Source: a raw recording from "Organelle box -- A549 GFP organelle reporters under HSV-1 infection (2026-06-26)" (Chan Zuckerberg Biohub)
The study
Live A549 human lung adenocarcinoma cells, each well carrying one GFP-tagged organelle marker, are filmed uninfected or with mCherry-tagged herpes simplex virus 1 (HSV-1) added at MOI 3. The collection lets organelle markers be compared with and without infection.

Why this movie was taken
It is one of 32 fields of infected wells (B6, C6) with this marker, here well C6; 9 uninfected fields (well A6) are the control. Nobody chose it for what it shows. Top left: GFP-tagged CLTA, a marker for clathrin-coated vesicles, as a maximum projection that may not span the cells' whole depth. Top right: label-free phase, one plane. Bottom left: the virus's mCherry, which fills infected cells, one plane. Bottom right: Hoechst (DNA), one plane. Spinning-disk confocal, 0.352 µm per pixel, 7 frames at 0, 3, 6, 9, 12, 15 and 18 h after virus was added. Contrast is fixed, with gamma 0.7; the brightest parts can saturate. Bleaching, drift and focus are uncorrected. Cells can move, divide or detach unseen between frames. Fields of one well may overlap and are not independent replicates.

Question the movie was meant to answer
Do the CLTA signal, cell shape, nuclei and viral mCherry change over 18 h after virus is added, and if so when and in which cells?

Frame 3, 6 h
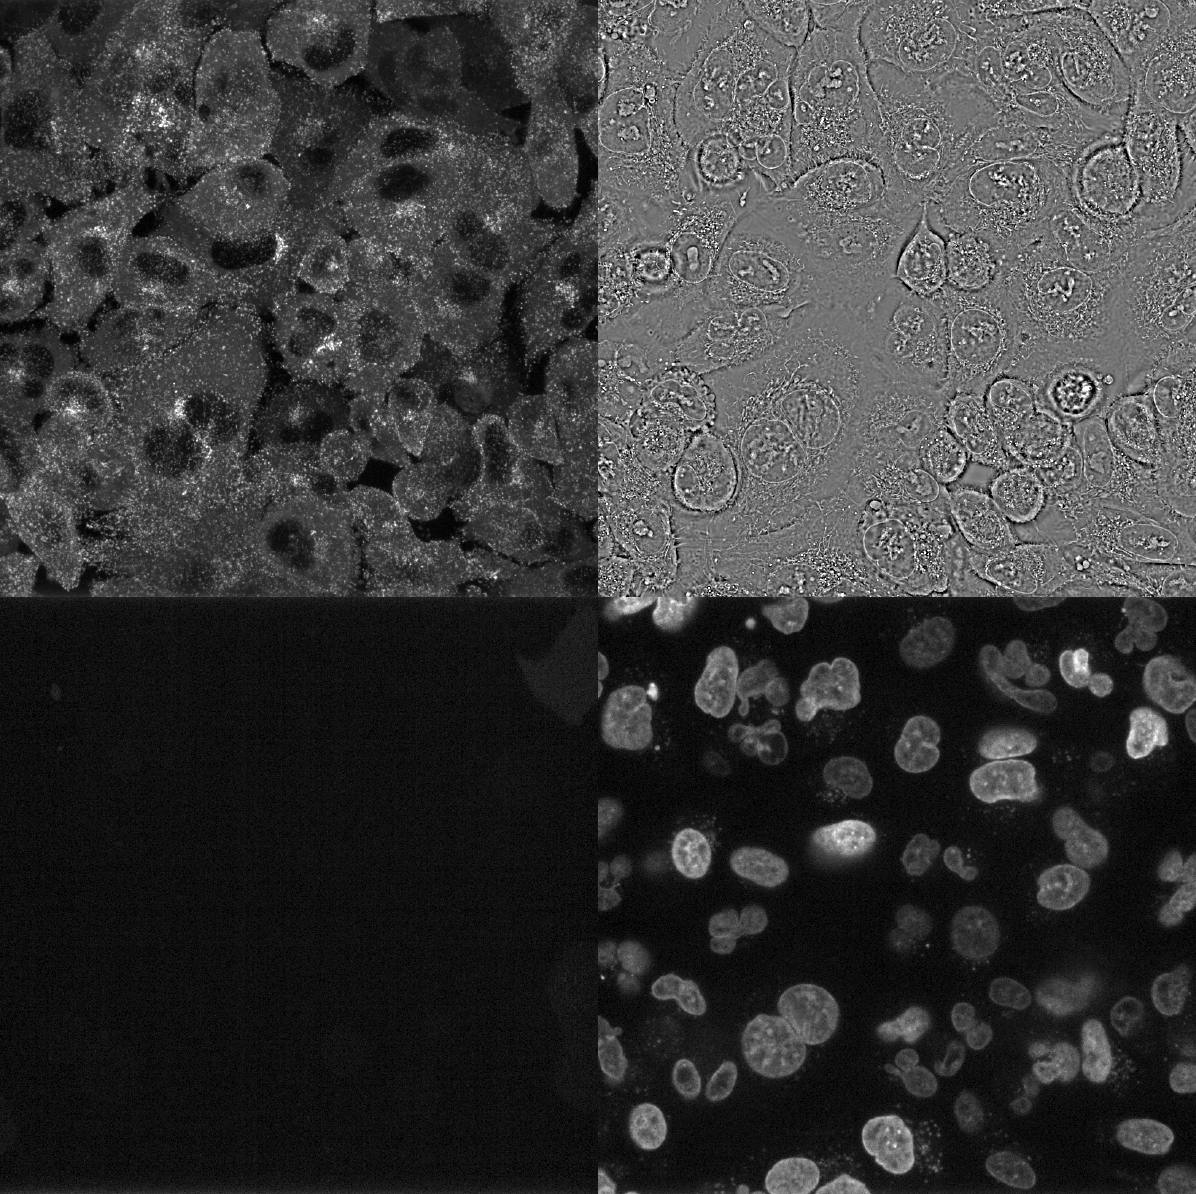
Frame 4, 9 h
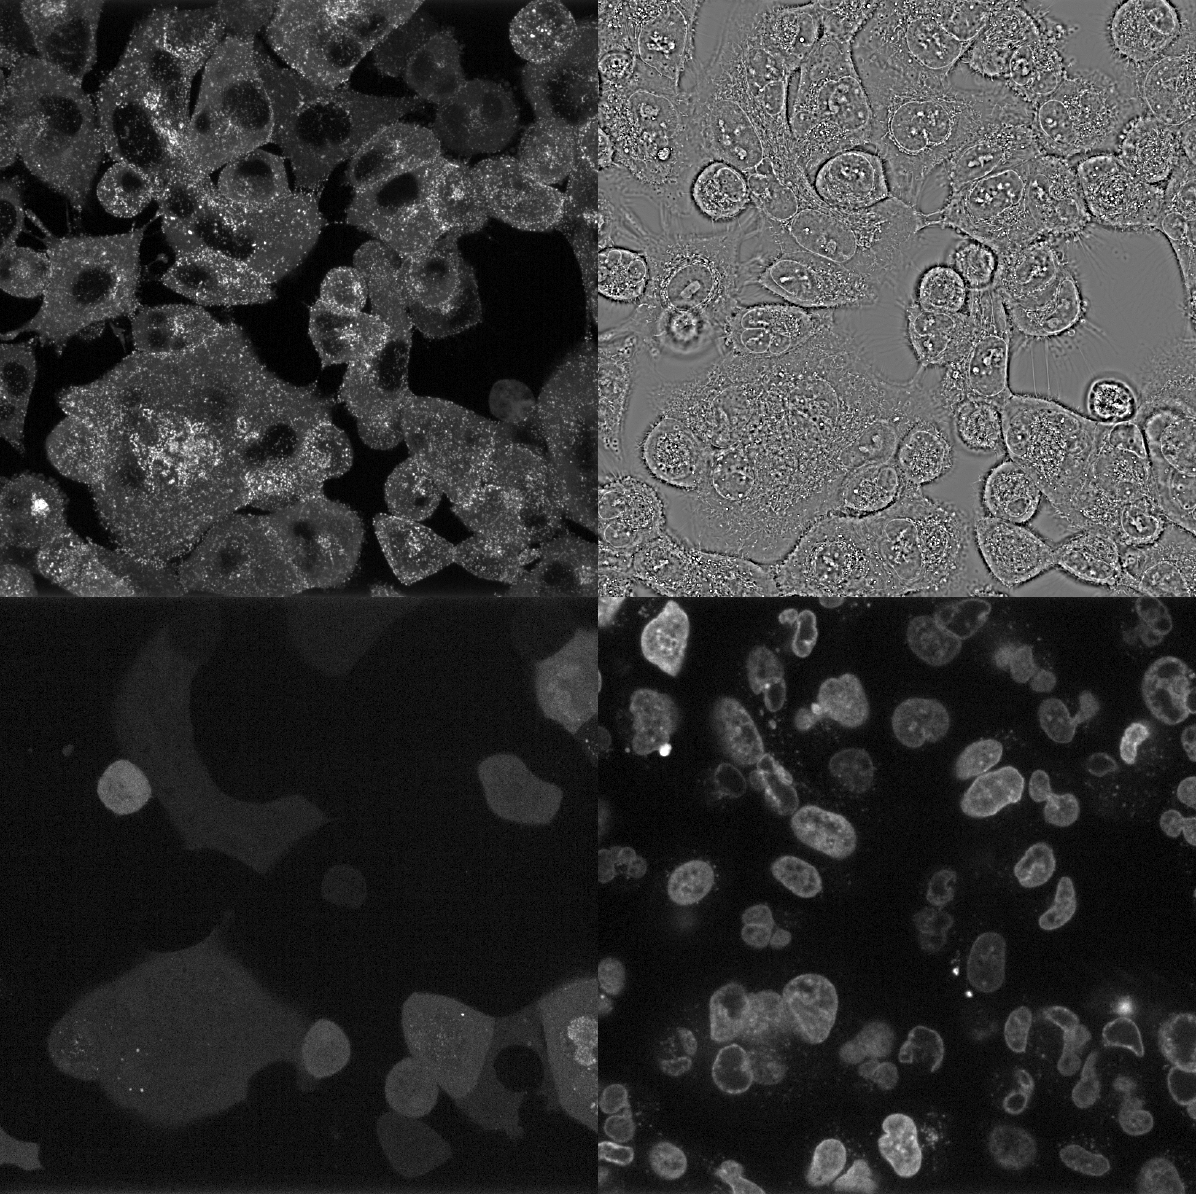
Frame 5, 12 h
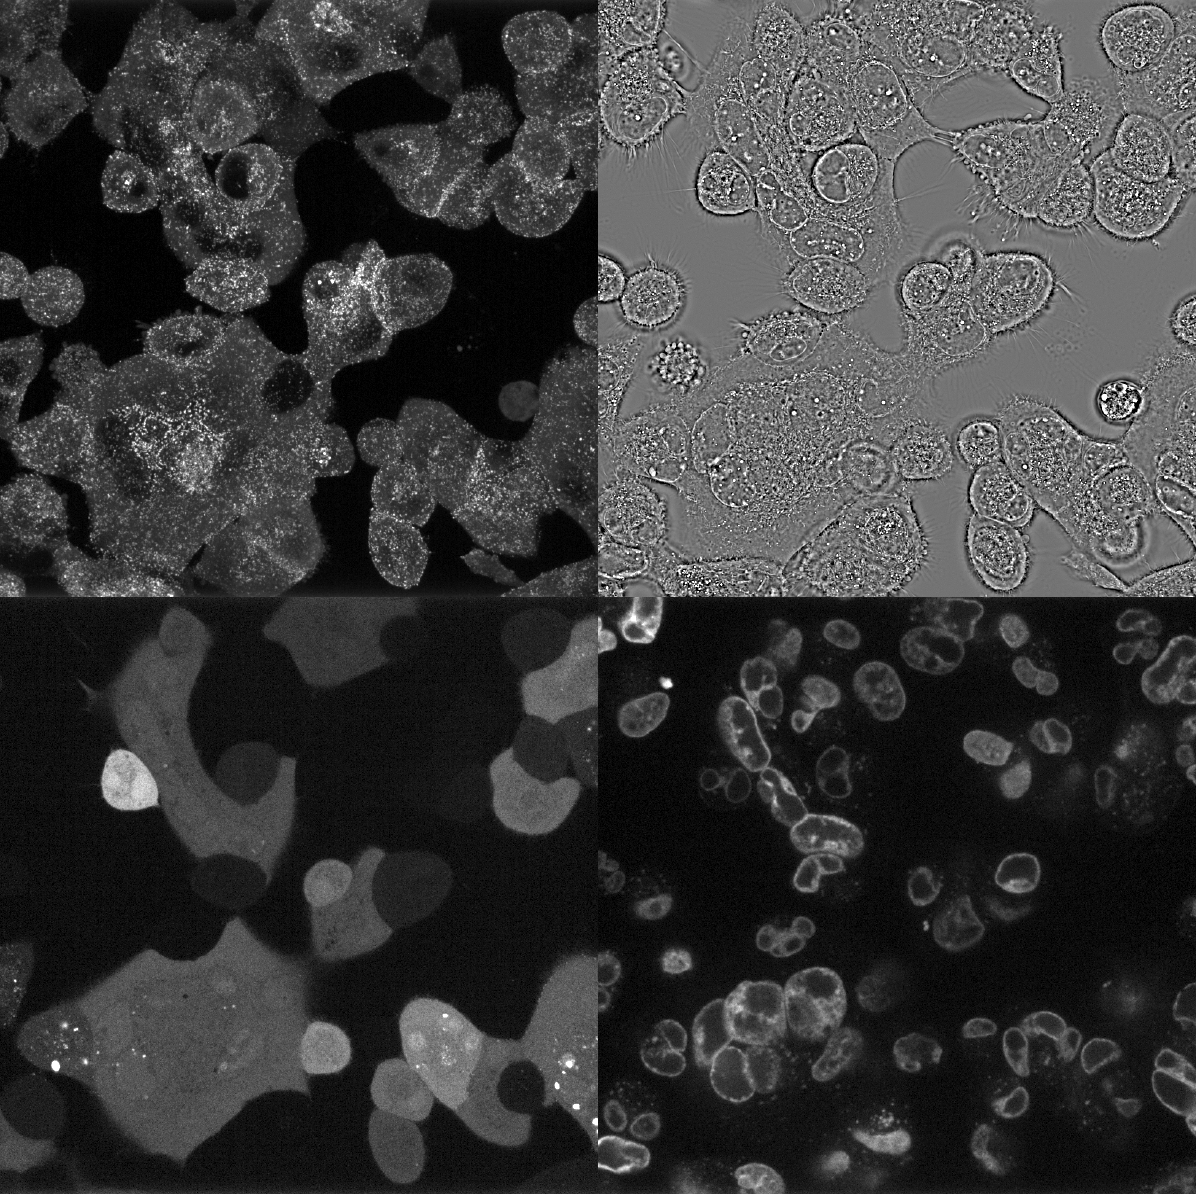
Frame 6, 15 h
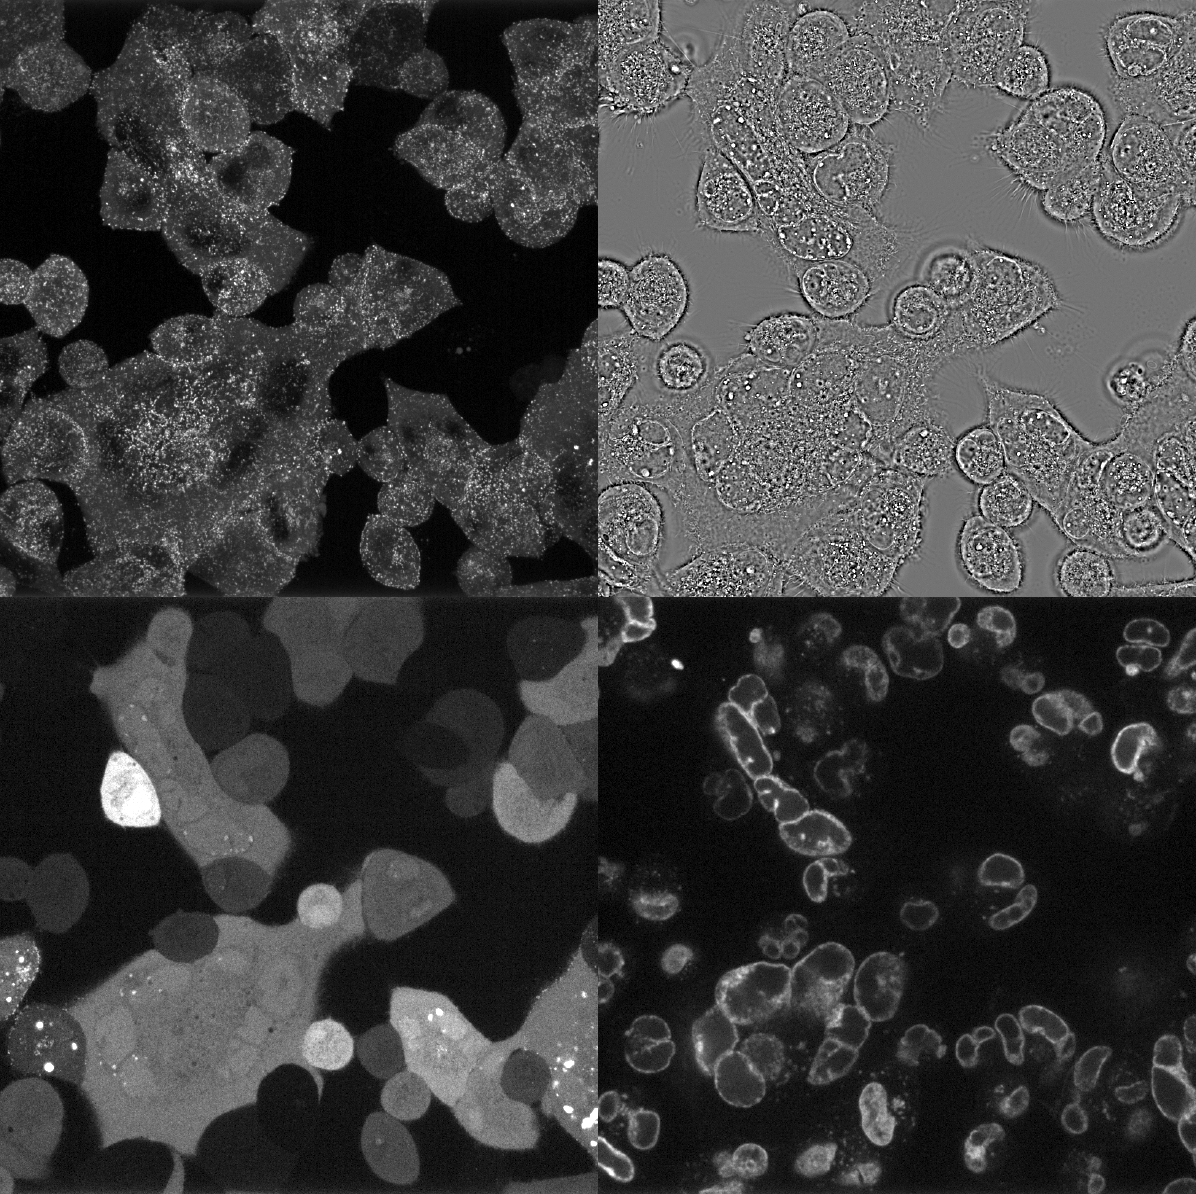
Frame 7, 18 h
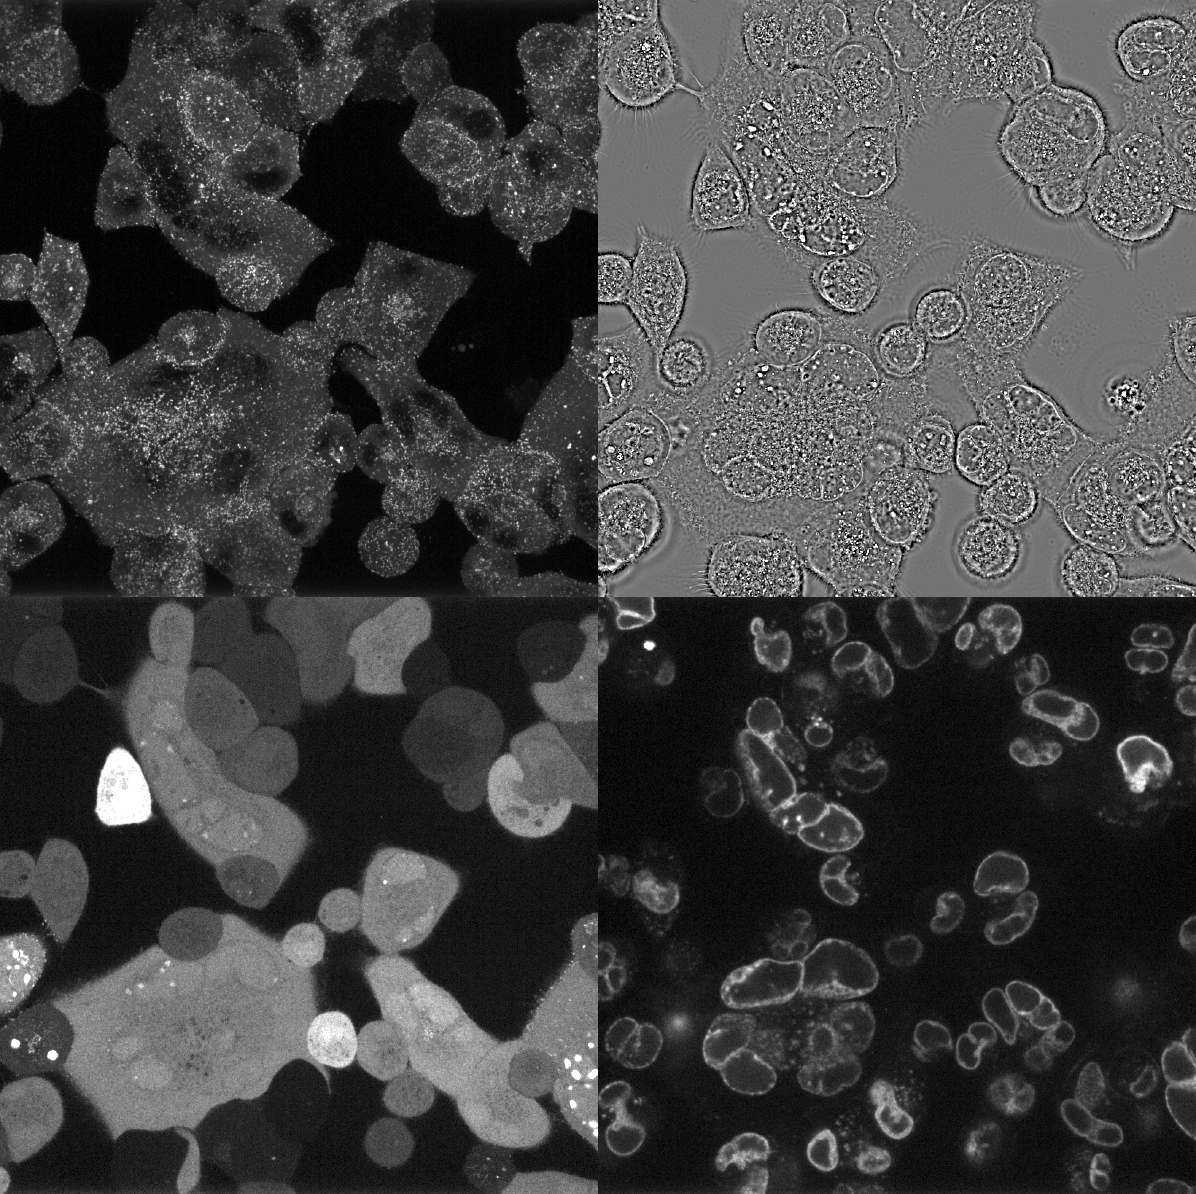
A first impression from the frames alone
Apparent fusion followed by arm withdrawal, with an extra rounded body left behind: possible syncytium fission, or a fusion that never happened. A neighbour separated from the giant cell by a thin mCherry gap at 12 h looks like a continuous arm at 15 h. At 18 h the arm is gone and two small rounded mCherry-positive bodies lie where one was obvious before. The newer body has roughly syncytium-like brightness. Three readings fit: a retracting syncytium pinched off a cytoplast or nucleated piece; the neighbour only abutted or overlapped the giant cell and then rounded away; or a rounded cell moved in unseen. The first would mean that virus-induced fusion can be partly undone by contraction. The second would remove the best fusion event in the notes.

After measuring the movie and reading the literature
Retracting arm of a fused cell, no fission
In this one event a herpes-infected giant cell probably merged with a neighbour and then drew back the arm this left, while the "extra" round body beside it is a separate cell already visible hours earlier.

The decisive test of fusion, cytoplasmic continuity, cannot be run on frames 3 h apart with one mCherry plane, and matching nuclei by size failed. What follows concerns one event.

The question was whether an HSV-1 giant cell gave back part of itself: a neighbour seems to join it at 15 h, the arm disappears at 18 h, and an extra rounded body lies there.

The arm and its loss are seen. At 12 h a dark mCherry line separates neighbour and giant; at 15 h signal runs unbroken to the angular cell; at 18 h the giant ends short of it. The extra body is not new. Phase and GFP show both rounded cells at 9, 12, 15 and 18 h, four of four frames, the second beside the angular cell while the arm is whole. In mCherry it is dim at 15 h (61-68, background 28) and 357 at 18 h, and its nucleus comes into focus only then. A single optical plane, perhaps with late expression, made it look new. Its brightness does not tie it to the syncytium (giant 321, unjoined angular cell 361). The first reader's refutation test, tracing the body to a separate cell at 15 h, is met.

That fusion never happened is less likely but open. Both possible 9 h precursors of the neighbour were mCherry-negative, yet at 12 h it lay within 8% of the giant; a match within 10% occurs in 6 of 105 other regions. The dark gap holds 49 units where free edges give 21-24, and GFP there is 127 against 140 in the giant, so material bridges it, though overlapping edges could do this. At 15 h no seam crosses the arm, while the angular border is plain. Footprints add up: 4493 plus 620 µm² before, 5099 after. The arm holds no nucleus; the giant goes from about seven to eight by eye.

Against this, unrelated cells brighten as fast (angular +156 in 3 h), and in B6_1 a brightness-matched nucleated cell touching a syncytium at 12 and 15 h is separate at 18 h.

The footprint then falls to 4577 µm². A small fragment outside the planes cannot be excluded; the force withdrawing the arm is untested.

None of three other infected fields shows clear fission. There is no source paper. HSV-1 syncytia are known (PMC5962101); searches found no virus-induced fission. Conclusion: probably ordinary fusion and arm retraction, with a false fission created by single-plane imaging.

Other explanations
1. Syncytium fission that made the second body (about 2%). For: similar mCherry at 18 h (357 against 321). Against: the body is present at 9, 12 and 15 h, 3 of 3 earlier frames, the last with the arm still whole; an unjoined cell has the same level (361).
2. The neighbour only abutted or overlapped, then moved away (about 17%). For: mCherry gap at 12 h; the bridge could be overlapping edges; in B6_1 a nucleated cell with matched brightness and no strong seam separates by 18 h. Against: both round bodies have earlier identities, and no free cell nearby carries the neighbour's large nucleus at 15 or 18 h.
3. A small non-nucleated fragment was lost outside the planes or left on the angular cell (about 5%). For: footprint falls 522 µm² from 15 to 18 h. Against: no fragment is seen in GFP or phase; contraction or thickening would do.
4. The angular cell briefly fused with the arm, then split (low, about 3%). For: its mCherry converges on the giant's (52/177, 208/285, 361/321). Against: a clear step at 15 h, and the same rise before (+156) as after (+153); a separate cell rose 45, 174, 329.
5. A cell moved in unseen (about 3%): not needed, since the body can be followed locally, though 3 h steps leave a swap possible.

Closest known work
Nearest opened: PMC5962101 (passages). HSV-1 syncytia in Vero cells arise with syncytial mutations or salubrinal; it says fusion is otherwise rare. Same: HSV-1 multinucleate cells. Different: fixed cells in the passages read, nothing on arm withdrawal or fission. Left as new: nothing beyond one live example of arm withdrawal.
PMC4690882 (passages): small HIV-1 T-cell syncytia making transient contacts. Same: live syncytia touching other cells. Different: virus and cell type; no fission in the passages returned.
PMC5289631 (passages): review of HIV syncytia; motile syncytia are the nearest match; "fission" in its opening means cell division.
PMC8472861 (passages): henipavirus syncytia review; the search for retraction or detachment returned only a reference-list hit.
PMC12499918 (not opened): abstract reports HSV-1 evolving towards syncytial plaques in Vero cells.
Five syncytium-dynamics searches returned no report of virus-induced fission; this is not proof of absence.

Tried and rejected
Whole-frame phase correlation for drift: mCherry and GFP shifts are mostly a few pixels (largest about 10), but label-free phase gave meaningless jumps, so local tracking was used. Threshold segmentation merged the giant with the angular cell at 15 h, so a seeded watershed was used. Brightness as proof of identity was rejected: the angular cell and second body both match the giant at 18 h. The seven-cell 9 to 12 h comparison used untracked 9 h positions and was replaced by the 105-region match. Nucleus-size matching failed: areas of the two 9 h candidates are the same, giant-cell contours merge, and the second body's areas before 18 h are blur. Some 9 h background points fell in haze, so net values there were not used.

